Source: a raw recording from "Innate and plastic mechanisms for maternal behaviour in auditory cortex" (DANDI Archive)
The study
Isolated mouse pups emit ultrasonic distress calls, and virgin females can come to retrieve them while co-housed with a mother and litter. The authors imaged calcium in auditory cortex neurons of female mice during tones, pup calls and calls morphed in tempo, to ask how much call sensitivity is innate and how experience and oxytocin shape it.

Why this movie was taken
It is one of many recordings comparing cortical activity across experience and treatment, not chosen for what it shows. This virgin was imaged in vivo 24 h after her first retrieval. Earlier, during co-housing, slowed calls were played while her oxytocin neurons were inhibited with halorhodopsin. Pup calls with changed inter-syllable intervals were played during this recording; the session label includes 71b, listed as a prototypical call. Sound times are not stored. Neurons express synapsin-driven GCaMP6f (grey, brighter when calcium rises with firing). Single two-photon panel, 232 frames, about 0.26 s apart, 0 to 59.14 s, excerpted from a longer recording (raw frames 108-341 of 1620). Three-frame running mean (0.8 s), light smoothing, fixed contrast, gamma 0.7; no motion or bleaching correction, so shifts of the whole image may occur. Scale not recorded.

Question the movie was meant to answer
Which neurons, if any, change calcium during playback of tempo-morphed calls in this treated animal, and when and how strongly?

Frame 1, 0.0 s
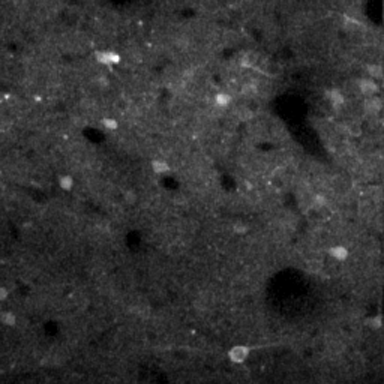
This is a patch of auditory cortex in a living virgin female, where neuron cell bodies sit in a felt of axons and dendrites, the neuropil, threaded by blood vessels. When a neuron fires, calcium enters through voltage-gated channels and binds GCaMP6f, which brightens within a few hundred milliseconds and dims over about a second, so brief bursts outlast the spikes themselves. In other work, excitatory cells here fire sparsely to sound, held in check by local inhibition. Playback of calls with altered syllable timing asks which cells tolerate the new tempo after a first retrieval and oxytocin-neuron silencing during co-housing.

At this moment most neurons are dim, barely above the neuropil, as expected of cells with low resting calcium. About a dozen somata stand out. One near the lower edge is a ring with a dark nucleus and a thin process, showing the indicator excluded from the nucleus, as in a healthy cell. Several others are evenly filled, which may mean heavy expression with nuclear entry, so their brightness alone is not evidence of firing. The large dark gaps, including an elongated one, are probably vessels, since blood carries no indicator; smaller ones may be capillaries or unlabelled cells.

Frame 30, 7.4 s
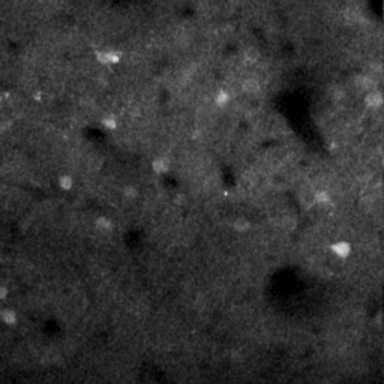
Activity here is sparse: single neurons fire and recover while most neighbours stay quiet. The ring-shaped neuron near the lower edge, already bright at the start, fades over about 4 s, its soma and process together, until it is almost lost in the neuropil. It was probably caught in the tail of a burst, with calcium being pumped out. A compact neuron toward the left brightens to a peak near 2.0-2.5 s, decays by about 5 s, then rises again to a smaller peak near 6.4 s. Vessel outlines hold still, so these are probably two separate bursts. The soma beside the dark upper-left vessel peaks near 6.1 s. Around 2.6-2.8 s several separate spots, two of them along the upper edge, brighten together and fade within about a second, probably boutons or dendrites. A branched process beside the small lower-left vessel lights at about 3 s. Without sound times, none of this can be called a response to calls.

By 7.4 s, vessel outlines, fine processes and many somata change together, so the tissue has probably moved in depth. The newly visible pale cells, and the brighter soma above the large lower-right vessel, are therefore not safe evidence of firing.

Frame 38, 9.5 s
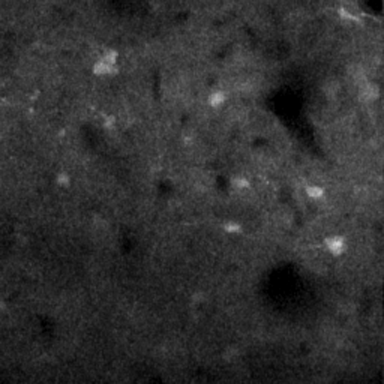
The tissue moves sideways and in depth through this whole interval, so the neurons' brightness mostly reports which slice of each cell is imaged. Small vessels change shape, the upper-left bright soma becomes lobed, cells at the lower-left edge disappear, and a process comes into view beside the upper-right vessel by 9.2 s. The cause is not visible, but body movement of the animal is likely.

The most striking brightening belongs to a neuron lying between the elongated vessel and the bright soma above the large lower-right vessel. Dim at 7.4 s, it peaks around 8.2-8.4 s with thin processes beside it, then dims by 9.5 s. A short spike burst could do this, but the soma brightens just as the tissue leaves its earlier plane, its outline changes, and it dims unevenly rather than in the smooth fall expected of calcium clearance. It is therefore only a weak candidate for firing. The bright soma above the large lower-right vessel rises and falls over nearly the same moments and changes shape, which also points to the plane. The two somata appearing near the small central vessel are probably plane changes too.

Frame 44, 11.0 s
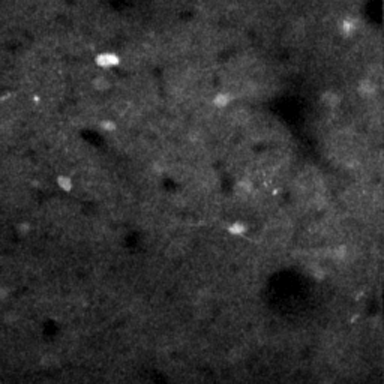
The tissue is sliding back through the focal plane, so most brightness changes here report which slice of each neuron is imaged, not its firing. Between 10.0 and 10.5 s the upper-left soma turns from lobed and patchy to compact and very bright, just as the vessel below it sharpens and somata toward the left edge reappear. A calcium rise would not reshape a cell and a vessel together, though some firing cannot be excluded. The process beside the upper-right vessel gives way to a rounded, soma-like profile, and the soma above the large lower-right vessel fades to a faint process.

The neuron that was bright near 8.3 s vanishes between 9.5 and 9.7 s, faster than GCaMP6f normally clears, so a plane change accounts for its disappearance. The neuron above and left of the large lower-right vessel climbs steadily from about 9.2 s to 11.0 s, but processes appear on both sides as it does, so its firing is also unproven.

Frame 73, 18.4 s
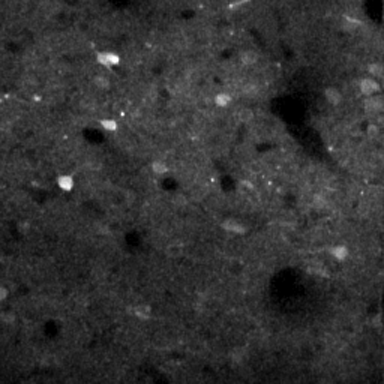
Several neurons now give good evidence of firing, because the tissue settles by about 12 s and vessel outlines then hold steady. The compact neuron toward the left climbs to a plateau at 13.3-14.6 s, when a process lights up beside it, falls to about half by 17.4 s, then rises again by 18.4 s. These are probably two bursts, though the depth shift may add to the first rise. The neuron above and left of the large lower-right vessel peaks at 11.8 s and fades to near its resting level by 14.8 s, mostly in steady tissue, as expected of calcium clearance after a burst.

Fine processes brighten in groups. A branched neurite and a spot beside a small central vessel peak near 12.5 s, a string of bead-like spots leading from the upper-left vessel follows at about 13.1 s, and one bead beside that vessel stays bright until about 17 s. At 16.6-17.2 s a beaded neurite along the upper edge, including two spots that flashed near 2.7 s, lights together with a ring-shaped soma toward the lower edge and neurites near it. Another ring soma, beside the left neuron, flares weakly near 16.1 s. The processes are probably axons with boutons or thin dendrites, and their shared timing suggests common input. Most cell bodies stay quiet, and no link to calls can be drawn.

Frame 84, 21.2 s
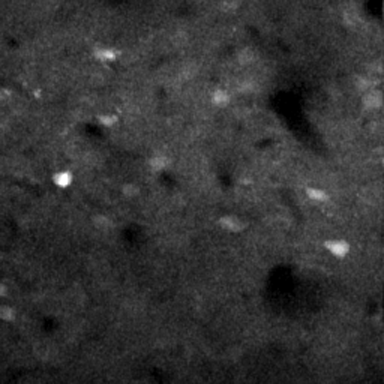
Until about 20.5 s the tissue holds steady, and the soma beside the dark upper-left vessel gives a clear transient. It rises from about 18 s to nearly twice its earlier brightness at 19.5 s, then dims, probably a short burst. A spot next to a small central vessel, part of the branched neurite active near 12.5 s, brightens and dims over the same second or so, so soma and neurite may share input. Another spot lights beside the soma above the large lower-right vessel by 19.5-19.7 s without that soma changing, probably a bouton or dendrite segment. The spot beside the upper-left vessel fades from 18.4 s while the soma next to it rises, so the two are probably separate. The left neuron, which had just rebounded, dims from 18.7 to 20.0 s, consistent with calcium clearance.

From 20.7 to 21.2 s the tissue shifts in depth again: vessels blur and change outline, the spots vanish and the two upper-left somata become patchy. The brighter left and lower-right neurons are therefore not safe evidence of firing. A soma also appears about where the 8.2 s candidate lay, probably the same cell. Its return with a depth shift further weakens that earlier rise as evidence of a burst.

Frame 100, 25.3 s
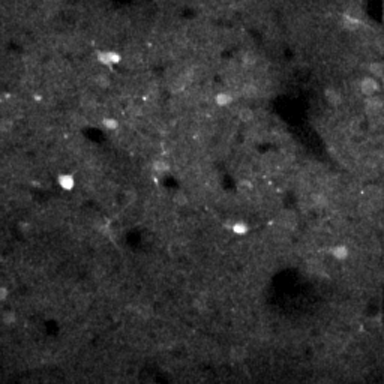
The neuron above and left of the large lower-right vessel gives a very strong signal, a burst of firing that depth movement partly hides. Pale at 21.2 s, it becomes a ring-like soma with fine processes by 22.5 s, then a very bright body with beaded processes on both sides at 23.3 s. Calcium entering soma and dendrites together would do this, though the slice changes too: the processes break into isolated spots by 24.1 s, and a paler profile, another part of the cell or a neighbour, appears beside the soma. By 25.3 s the vessels are back at their earlier depth, and the soma is still about six times brighter than at 20 s, so a real calcium rise is secure. Soma and nearest bead have begun to dim, consistent with early clearance.

The left neuron, with dendrites briefly visible, likewise comes out of the shift about 1.6 times brighter than before it, so it probably fired as well. The 8.2 s candidate fades by 22.5 s as the plane moves, so its firing remains unproven. A branched process beside the small lower-left vessel and the neurite near the central vessels appear at 24.3-24.8 s. They came into view as vessels sharpened, but both have lit before in steady tissue, so brief firing is equally possible.

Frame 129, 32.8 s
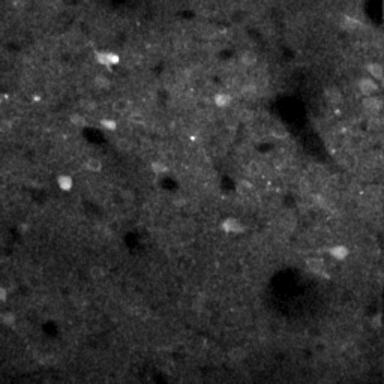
The burst in the neuron above and left of the large lower-right vessel now ends convincingly: the soma dims steadily from 25.3 s to a pale remnant by 29.2-30.2 s while vessel outlines hold steady, as expected when calcium is pumped out. The paler profile beside it then brightens by 31.5 s, and more by 32.8 s, with a tapering process. Because the two rise and fall independently in steady tissue, that profile is probably a neighbouring neuron starting its own burst.

At about 26.4-27 s several separated structures light nearly together, more than chance timing would give. They include a thin neurite with a bright spot near the small central vessels, further neurite segments in line with it, a soma left of the upper-left vessel that flares for about half a second, and, slightly later, the soma beside that vessel. Shared input is likely, though several pieces may belong to one axon. The spot returns near 32.3 s with its neurite fainter, so the fibre was active twice. The left neuron falls until 27.6 s, rises sharply again by 28.2 s, then declines, so its lasting brightness comes partly from repeated bursts. A ring-shaped soma near it brightens slightly by 32.8 s. No link to calls is established.

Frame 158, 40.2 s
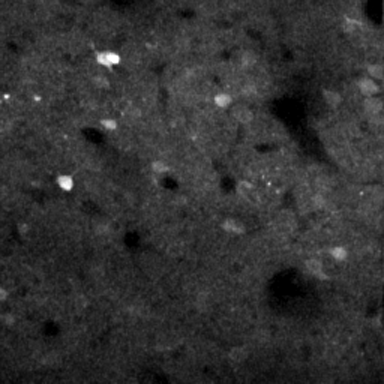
Several neurons probably fired during or just after a large depth movement. The tissue shifts at 33.8-36.4 s, when vessels blur or displace, a soma appears briefly beside a small vessel and the upper-left somata turn pale, exposing a long dendrite. From 36.6 s vessel outlines again resemble those at 32.8 s, so the two times can be compared. The left neuron is now clearly brighter, peaks near 37.4 s, dips by 38.9 s and rises again by 39.9 s, suggesting two bursts before its calcium had cleared. The upper-left pair is about 1.7 times brighter than before the shift in the same plane and fades only slowly, probably from added calcium.

The profile that began brightening at 31.5 s peaks at about 37.4 s, after the tissue has settled, then fades by 40.2 s, as expected of calcium clearance after a burst. The ring soma near the left neuron and the repeating bouton-like spot have not regained their brightness, so their signals had probably decayed. The short neurite beside a central vessel lights at 37.6-38.9 s and fades. It was also active near 12.5, 19.2 and 24.8 s, so the same process is being recruited repeatedly.

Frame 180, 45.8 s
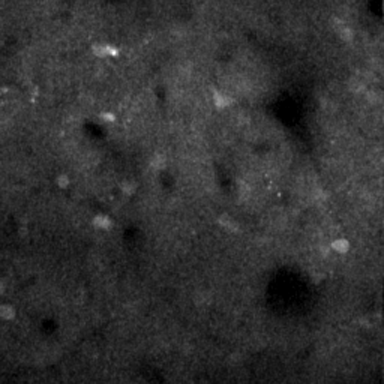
A neuron beside a small lower-left vessel gives the clearest burst so far: at 41.2 s its soma and several radiating dendrites light together, then the dendrites fade by 43.0 s and the soma is faint by 44.0 s. Vessel outlines hold steady throughout, so calcium probably entered both compartments during spiking and cleared faster from the thin branches, which have more membrane per volume. The left neuron dims steadily over the same period, consistent with calcium clearance after its earlier burst. A neurite near the lower edge brightens at 42.0-43.0 s, and a structure at the lower-right edge by 43.0 s; both are probably further local activity.

At 44.8 s the tissue shifts in depth again. The bright lower-right soma and the cell reappearing about where the 8.2 s candidate lay are therefore not safe evidence of firing. By 45.8 s the upper-left pair turns patchy, and a rounded soma appears where the dendrite-bearing neuron fired, probably another slice of it.

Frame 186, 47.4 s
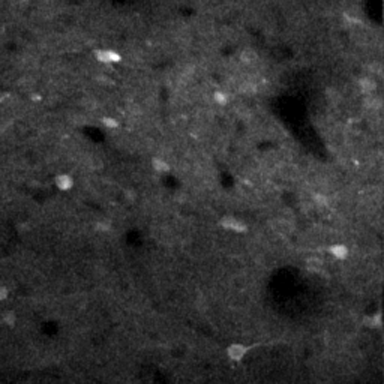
The tissue moves back toward its usual depth, so most changes again report slices re-entering focus. From 46.3 to 47.4 s vessels sharpen and the elongated one regains its tapered end, while the upper-left pair turns from patchy to compact and bright by 46.6-46.9 s. The left neuron and the lower-right soma, which gains a thin process, recover alongside, so neither is safe evidence of new firing. The rounded soma where the dendrite-bearing neuron fired at 41.2 s fades by 46.6 s without a lit dendrite, which supports the other-slice reading.

The ring neuron near the lower edge is the best candidate for a burst. Absent at 46.9 s, its soma and process appear together at 47.1 s and brighten by 47.4 s, much as in the first frame, and it is probably the same cell. Because it had earlier faded almost into the neuropil, high calcium is likely, but the continuing refocusing leaves its onset uncertain.

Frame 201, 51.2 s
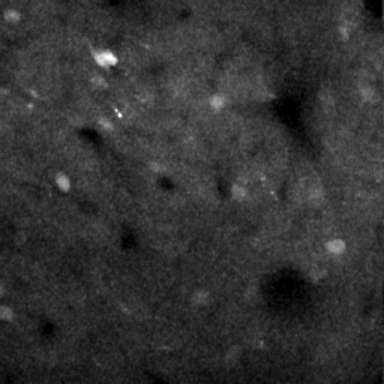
The left neuron probably fires a new burst while several fine processes become active with it in time. Its soma jumps in brightness by 48.1 s, with a short dendrite lit above it, then dims through 49.9 s as calcium is cleared. A long beaded neurite running to the elongated vessel, probably an axon with boutons, and spots beside that vessel's tip appear by 48.1 s and fade by 49.2-49.9 s. Refocusing may contribute to these onsets, but vessels hold nearly steady during the fading. A branched neurite and bead-like spots brighten next, at 48.9-49.4 s in steady tissue, and the bead beside the upper-left vessel peaks later still, at about 50.7 s. The same branch and beads lit at 12.5-13.1 s, with that last bead also lagging, and some of them weakly at 25.3-25.9 s. A fixed set of processes is therefore being re-recruited, each time soon after a depth movement.

The ring neuron near the lower edge dims from 48.1 to 49.9 s, supporting its earlier burst, though its process vanished quickly enough to suggest a plane change.

At 50.7-51.2 s the tissue shifts in depth: the elongated vessel blurs and the left neuron changes shape. The cell reappearing briefly at the 8.2 s candidate's site again tracks this movement, not demonstrable firing.

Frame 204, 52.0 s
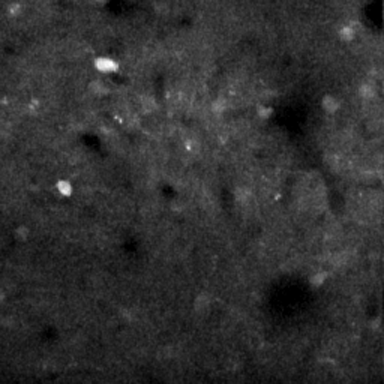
The tissue slides back through the focal plane, so the imaging again exposes different slices of the neurons more than it reports their firing. The soma above and to the right of the large lower-right vessel vanishes between 51.2 and 51.5 s, faster than GCaMP6f normally clears. The upper-right vessel meanwhile loses its side branch, and rounded somata appear on both sides of it by 51.7-52.0 s. The brighter upper-left soma turns from lobed to compact, as in earlier returns to this depth.

The left neuron dims at 51.5 s, then becomes compact and much brighter by 52.0 s; its changing outline makes refocusing the likelier cause, though added calcium cannot be excluded.

The paired bouton-like spots near the upper-left vessel persist but dim somewhat. Their brief appearance as three may come from averaging frames while the tissue moves. Another spot, within a pale halo near the small central vessels, becomes bright only at 52.0 s. It may be local activity, but could simply have entered focus.

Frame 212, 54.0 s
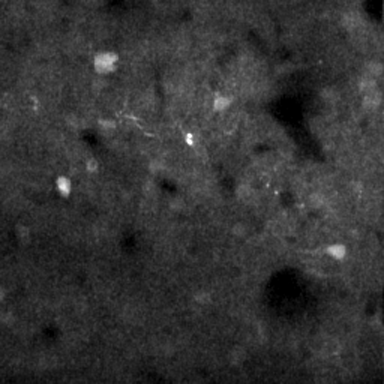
A pair of neurites probably carries a calcium rise, the most extended branch activity yet. The spot near the small central vessels, bright only since 52.0 s, grows stronger, and by 52.7 s a long process lights from it back to the vessel below the upper-left soma. Once the sideways shift of the tissue is allowed for, the spot sits where one flashed at 26.6 and 32.3 s, so the same fibre is probably active again. A shorter, branched neurite brightens alongside. The upper-left soma stays compact and does not flare, so its own firing is not the evident source. The upper-right vessel gains a fork by 52.7 s, however, so refocusing may have exposed part of these processes. Both dim only slightly by 53.3 s.

At 53.8 s the tissue shifts in depth: the upper-left soma turns lobed and the long process disappears, too abruptly to count as calcium clearance. The spot survives, so it probably extends through depth, as a dendrite or a steeply running axon would; its multiple images probably come from averaging displaced frames. A pale ring soma becomes visible near the left neuron, and the soma above the large lower-right vessel returns with its process. Both arrivals track movement rather than demonstrable firing.

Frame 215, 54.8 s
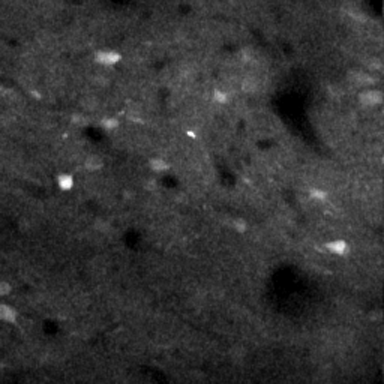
The spot near the small central vessels probably still holds high calcium, because it stays bright through a depth shift that changes almost everything around it. Its paired images resolve into one short, slanted profile by 54.8 s, supporting the earlier view that averaging displaced frames had multiplied a single structure. A fibre running steeply through the plane, dendrite or axon, remains likely, and its nearly 3 s of brightness suggests repeated or prolonged calcium entry, although its source is not visible.

The branched neurite fades progressively to short fragments. Clearance from a thin branch could act that fast, but the tissue is sliding too: the upper-left soma flattens, the ring soma near the left neuron loses its dark centre, and somata enter at the lower-left edge. The compact left neuron, the brighter, tapered lower-right soma and the cell returning at the 8.2 s candidate's site therefore cannot be taken as newly firing. That cell's repeated return with movement further weakens the original burst reading.

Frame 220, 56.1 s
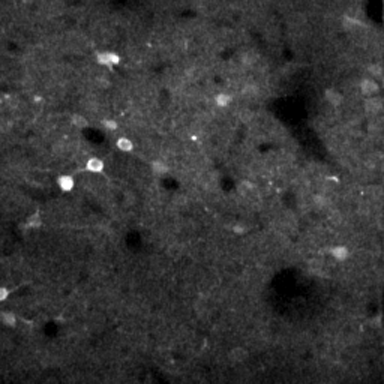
Several neighbouring neurons fire at nearly the same time, the clearest grouping of cell bodies here. The ring soma near the left neuron, pale at 55.0-55.3 s, brightens from 55.6 to 56.1 s as dendrites light on both sides. A second ring soma beside the upper-left vessel emerges at 55.6 s and is bright by 55.8 s. Their dark centres and sharp rims fit calcium rising in cytoplasm around indicator-free nuclei. The left neuron brightens too, and a cell at the lower-left edge shows a ring and process.

The tissue is also returning toward its usual depth: the lower-right soma dims and the cell at the 8.2 s candidate's site disappears. Refocusing could exaggerate these onsets, but the second ring was invisible every earlier time the tissue rested at this depth, and both keep brightening after 55.8 s as nearby vessels hold steady, so real firing is likely. Shared input, from sound or from arousal linked to movement, could recruit them together; without sound times neither can be chosen. The long-lasting spot shrinks and dims slightly.

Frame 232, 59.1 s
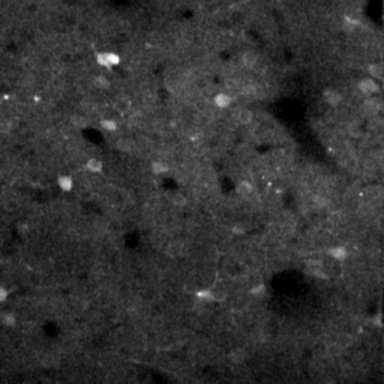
The grouped burst now ends as calcium is cleared. The two ring somata peak by 56.3 s and dim smoothly, each losing half its signal in about 1 s; the one beside the upper-left vessel has almost vanished by 58.6 s, while the dendrites beside the other are mostly gone by 57.1 s. Vessel outlines hold nearly steady, which strengthens the earlier reading of real, near-simultaneous firing. The left neuron dims more slowly, taking about 2.3 s to fall by half, probably because it carried more calcium or kept firing. The long-lasting spot and the short process near the elongated vessel's tip also decay, so the shared activity is over.

A different unit then becomes active. Left of the large lower-right vessel, a small body with a thin neurite rising from it emerges at 58.1 s, peaks near 58.6 s and dims only slightly by 59.1 s. Body and branch light together in steady tissue, so this is probably a burst in one neuron, although a slight depth drift could add to it. A paler profile beside the vessel appears with it. Without sound times, neither the group nor this later burst can be tied to calls.

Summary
Most auditory cortex neurons in this virgin stay quiet (her state is not recorded), while a few fire in bursts. Each burst lets calcium in through voltage-gated channels, GCaMP6f brightens, and pumps then clear the calcium over seconds. A ring-shaped neuron near the lower edge faded within about 4 s of the start and probably fired again near 47.6 s. The left neuron rose repeatedly, near 2, 6.4, 13.5, 18.7, 28.2, 37.4, 39.9, 48.1 and 56.1 s, and once more behind the movement at 21-24 s. The soma beside the upper-left vessel peaked near 6.1, 19.5 and 27.1 s. The neuron above and left of the large lower-right vessel burst near 11.8 and 23-25 s; a neighbouring profile rose from 31.5 s to a peak at 37.4 s. At 41.2-41.5 s another neuron lit soma and dendrites together, and its dendrites faded first. Two ring somata and the left neuron brightened together at 55.6-56.1 s, and a small neuron with a neurite peaked near 58.6 s. Five times the tissue moved in depth (about 7.4-11.5, 20.7-24.3, 33.8-36.4, 44.4-47.5 and 50.7-55.8 s), swapping slices of cells and mimicking activity.

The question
The movie answers this partly. It shows which neurons probably change calcium and when, but not whether calls caused it, because sound times are missing and no unaltered-call or silent comparison of this animal is available. The strongest evidence comes from steady tissue: the soma at 18-20 s, the decay at 25.3-30.2 s, the left neuron's rebound at 28.2 s, the soma and dendrites at 41.2-44.0 s, the two rings' peak and fall at 56.1-58.6 s, and the small neuron at 58.1-59.1 s. Some changes are large: the neuron above and left of the large vessel ended the 20.7-24.3 s movement about six times brighter than before it, at the same depth. The cell bright at 8.2 s more likely entered focus. Activity is sparse across cells but not simply staggered, since groups brightened together near 12.5-13, 26.5, 48-49 and 56 s; refocusing may add to the groups just after movement. One animal and one treatment cannot show effects of tempo, experience or oxytocin.

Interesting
1. Activity tends to follow tissue movement. After each of the five movements the left neuron was brighter than before it at the same depth, and a set of branches and beads relit after several of them (12.5-13.1, 25.3-25.9 and 48.6-49.4 s, part of it at 37.6-38.4 s). Body movement or arousal may recruit these cells, but sound may drive both: in other mice, spontaneous and sound-evoked twitches both accompany auditory cortex activity (PMC13326863). Movement there often lowers sound-evoked firing instead (PMC6751373). Confidence is moderate for the association, low for its cause. Recording pupil, running and sound times with motion-corrected imaging would test it.

2. Small spots and neurites flashed without an evident soma, and several recurred at the same place. One was active near 26.6 and 32.3 s and again, for about 5 s, from 52 s. These may be boutons or locally active dendrites. Confidence is high that some are real signals, low for their identity. Fast volumetric imaging with sparse labelling could trace them, and axon-targeted GCaMP could identify boutons.

3. The left neuron's signal takes about 2-3 s to fall by half, against about 1 s in the two grouped ring cells; virally expressed GCaMP6f in visual cortex took about 0.35 s (PMC4177405). Much of its persistent brightness comes from repeated bursts, because it falls well below half its peak when none intervenes. It could keep firing as it fades, be an interneuron, or express too much indicator, which buffers calcium. Confidence is moderate for the difference, low for its cause. Targeted electrical recording with interneuron labelling and expression measurement would separate these.

